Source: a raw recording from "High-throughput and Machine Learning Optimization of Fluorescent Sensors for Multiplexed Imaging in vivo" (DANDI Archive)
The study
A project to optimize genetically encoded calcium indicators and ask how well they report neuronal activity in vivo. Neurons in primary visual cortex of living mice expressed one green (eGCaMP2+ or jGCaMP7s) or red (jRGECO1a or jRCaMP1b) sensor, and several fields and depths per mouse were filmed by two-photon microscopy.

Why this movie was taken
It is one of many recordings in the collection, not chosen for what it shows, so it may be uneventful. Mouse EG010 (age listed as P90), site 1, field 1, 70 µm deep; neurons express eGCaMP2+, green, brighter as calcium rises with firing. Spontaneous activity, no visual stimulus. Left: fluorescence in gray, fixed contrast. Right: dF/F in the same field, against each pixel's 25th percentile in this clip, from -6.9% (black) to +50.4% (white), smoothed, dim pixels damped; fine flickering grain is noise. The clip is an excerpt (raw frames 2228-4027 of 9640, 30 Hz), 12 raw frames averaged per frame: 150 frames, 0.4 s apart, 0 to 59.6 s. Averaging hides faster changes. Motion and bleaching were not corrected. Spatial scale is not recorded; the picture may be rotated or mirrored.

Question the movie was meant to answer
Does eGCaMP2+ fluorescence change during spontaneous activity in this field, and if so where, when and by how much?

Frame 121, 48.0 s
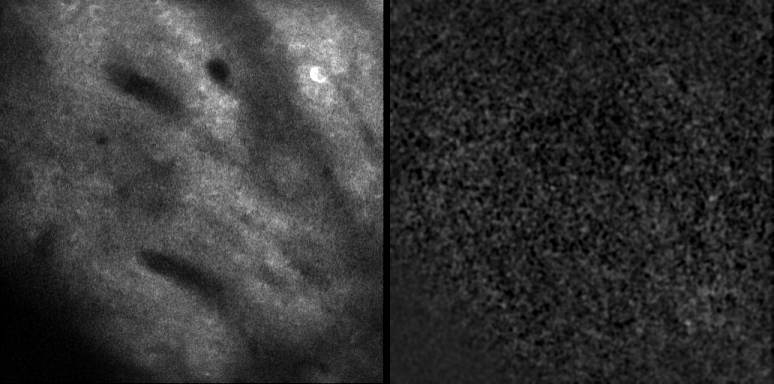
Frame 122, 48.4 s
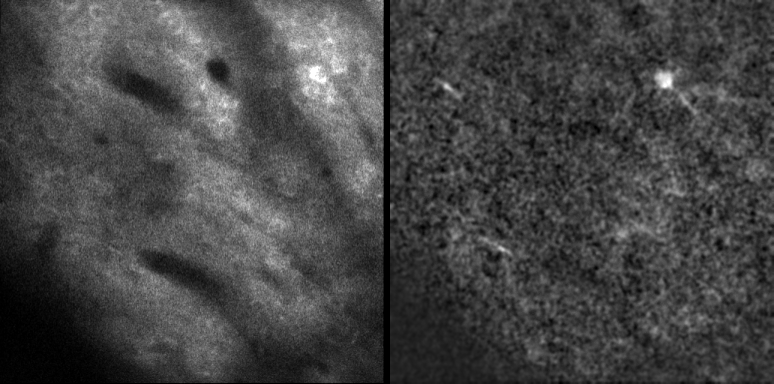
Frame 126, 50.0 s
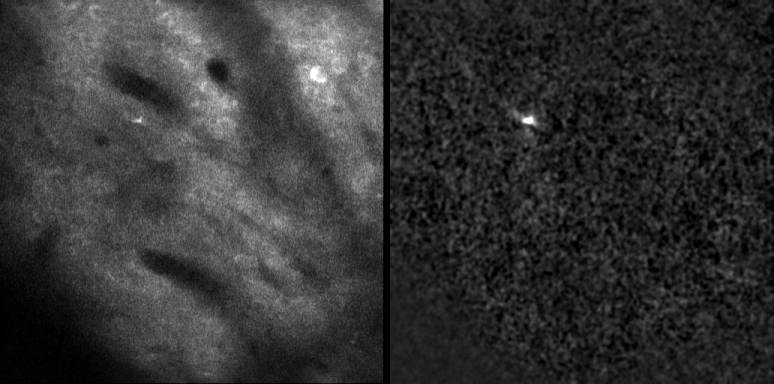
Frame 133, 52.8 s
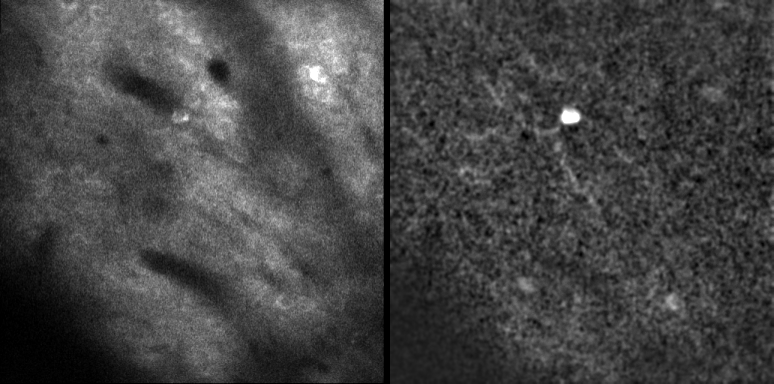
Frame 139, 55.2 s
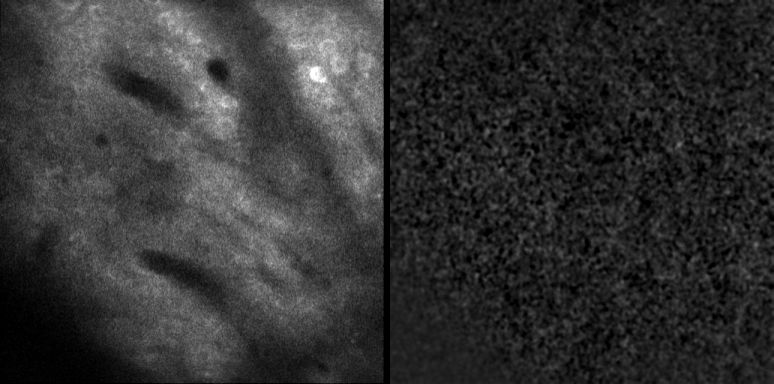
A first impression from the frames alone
Brief, strong calcium event in a structure smaller than a soma, possibly a local dendritic spike. Seen: the structure appears as a streak at 49.6 s, exceeds +50% as a small angular body with short extensions at 50.0 s, is a trace at 50.4 s and gone by 50.8 s. It shows in raw fluorescence, with no broad rise and no active soma. Known: dendrites can generate local regenerative calcium events. Inference: the small size, angular shape, growth from a streak and fast loss suggest a dendritic compartment or branch point. A grazed soma or a dendrite invaded by spikes from an out-of-plane soma would look similar.

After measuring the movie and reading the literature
Lone brief calcium flash in part of neuron
For about a second one spot smaller than most active cell bodies lit up with calcium while nothing else in the view passed the detection threshold; it is more likely a branch, or the edge, of an active cell lying outside the imaged plane than a purely local dendritic spike, but this one recording cannot tell.

Whether this was a local dendritic spike cannot be decided here: the parent cell body, the 30 Hz frames and other depths were not available. What follows rests on one event at one site.

Something did flash. Just below the upper vessel a small body brightened by 41% at 49.6 s and 74% at 50.0 s, then fell to 18% and 11%. The image did not move, and four successive independent averages show it in one place, so averaging, baseline choice or excerpting did not create it. In this movie it is the only one of 23 strong events with the rest of the field below threshold. Being alone among its nearer neighbours is ordinary: 10 of 23 events were.

Its shape favours a neurite, without proving it. It has the smallest area of 32 events, the least surrounding haze of 23, and a width of 4.5 pixels like two dendrite-like pieces at 4.0 and 5.5. Faint processes leave it on three sides. Against this, a width taken over all angles does not separate it from larger events, and one of the three compact events here is a bright spot on a visible cell body. It is also brighter than the dendrite-like streaks catalogued. A grazed cell body therefore keeps about 25%.

The reader's timing clues are weak. The "streak" is the later shape at 58% brightness, although a western segment was relatively brighter early, at about 2 sd. The fall, to 24% in one frame, is at the fast edge of the movie's range, not outside it.

Compact events appear in 5 of 5 other movies, with no strong near neighbour in 4 of 5; the rest of the field was quiet for only one such event, in one movie. Some compact events are spots inside somas, and the jGCaMP7s ones decay more slowly, so these show that such small flashes are common, not that they share a cause.

A single plane cuts most cells, so a cell-wide event can look isolated. That is the likeliest reading, at about 55% for a dendritic compartment of an unseen active cell; the unseen soma and its firing are inferred. Published work that imaged both parts found branch-only events rare: about 3% in V1 layer 5 tufts and a few per cent in layer 2/3 motor-cortex dendrites. Those are other preparations. A local event is left at about 13%. Branch-restricted events are already known, the closest opened report being PMC6974354, so what is new is one unresolved example with a new sensor.

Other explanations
1. Grazed soma edge or bright rim, or a small soma with primary processes: about 25%. For: bright, several processes, and one other compact event here is a spot on a soma; minimum width overlaps that of non-compact events. Against: no ring in the event map or quiet average; lowest halo of 23.
2. Local dendritic regenerative event without somatic firing: about 13%. For: field otherwise below z 8, 1 of 23; fast end of the decay range. Against: no measurable spread at 0.4 s; no parent soma to compare; low published rates. Untested, not refuted.
3. Glial, perivascular or other non-neuronal event: about 5%. For: it lies near a vessel. Against: kinetics match the neurons'; expression is stated as neuronal. Cell type untested.
4. Artefact: about 2%. Averaging 12 raw frames, the 25th-percentile baseline and the excerpt cannot create a branched spot at a fixed place in four successive, independent averages of the raw-intensity panel. They can hide a fast rise, spread or several short events, and the excerpt hides recurrence. The single-plane section can make a cell-wide event look isolated; that is the main concern and belongs to the best explanation.

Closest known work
Nearest: PMC6974354 (opened, passages): V1 L5 pyramidal dendrites with GCaMP6; about 3% of tuft transients branch-specific, almost all tuft events also in the soma. Same: two-photon dendritic calcium events in mouse V1. Differs: identified neurons with soma, trunk and tuft imaged, other sensor.
PMC6821494 (opened, passages): L2/3 and L5 dendrites in motor cortex with soma or trunk reference; most transients coincide with global events, independent ones rare. Differs: known parent cell, 15 Hz, behaving mice.
PMC6664352 (opened, passages): review of what dendritic calcium can mean, including backpropagating spikes and local events, and of how hard inference from one compartment is.
PMC8979587 (abstract only): spike-evoked calcium entry differs between L2/3 branches.
PMC10441480 (opened, passages): eGCaMP2+ engineering.
What is left as new: only one unresolved example with eGCaMP2+, without the parent cell.

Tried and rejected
Motion, saturation, duplicate frames: rejected. Growth from a streak: not supported at 0.4 s; a west-segment hint of about 2 sd remains. A co-active structure elsewhere: none above z 8; the strongest remote pixel in the event map is 14.0 at (y 65, x 76) against 90.3 for the body. Hidden ring soma: not visible. Minimum-over-angles width as a dendrite/soma classifier: failed, since it gives small values for many non-compact events. Radial profiles for an out-of-plane soma: not decisive. My earlier wording that the width alone set it apart from somas, and my 65%, were too strong and are lowered. The first frame-loading attempt failed for a missing module.

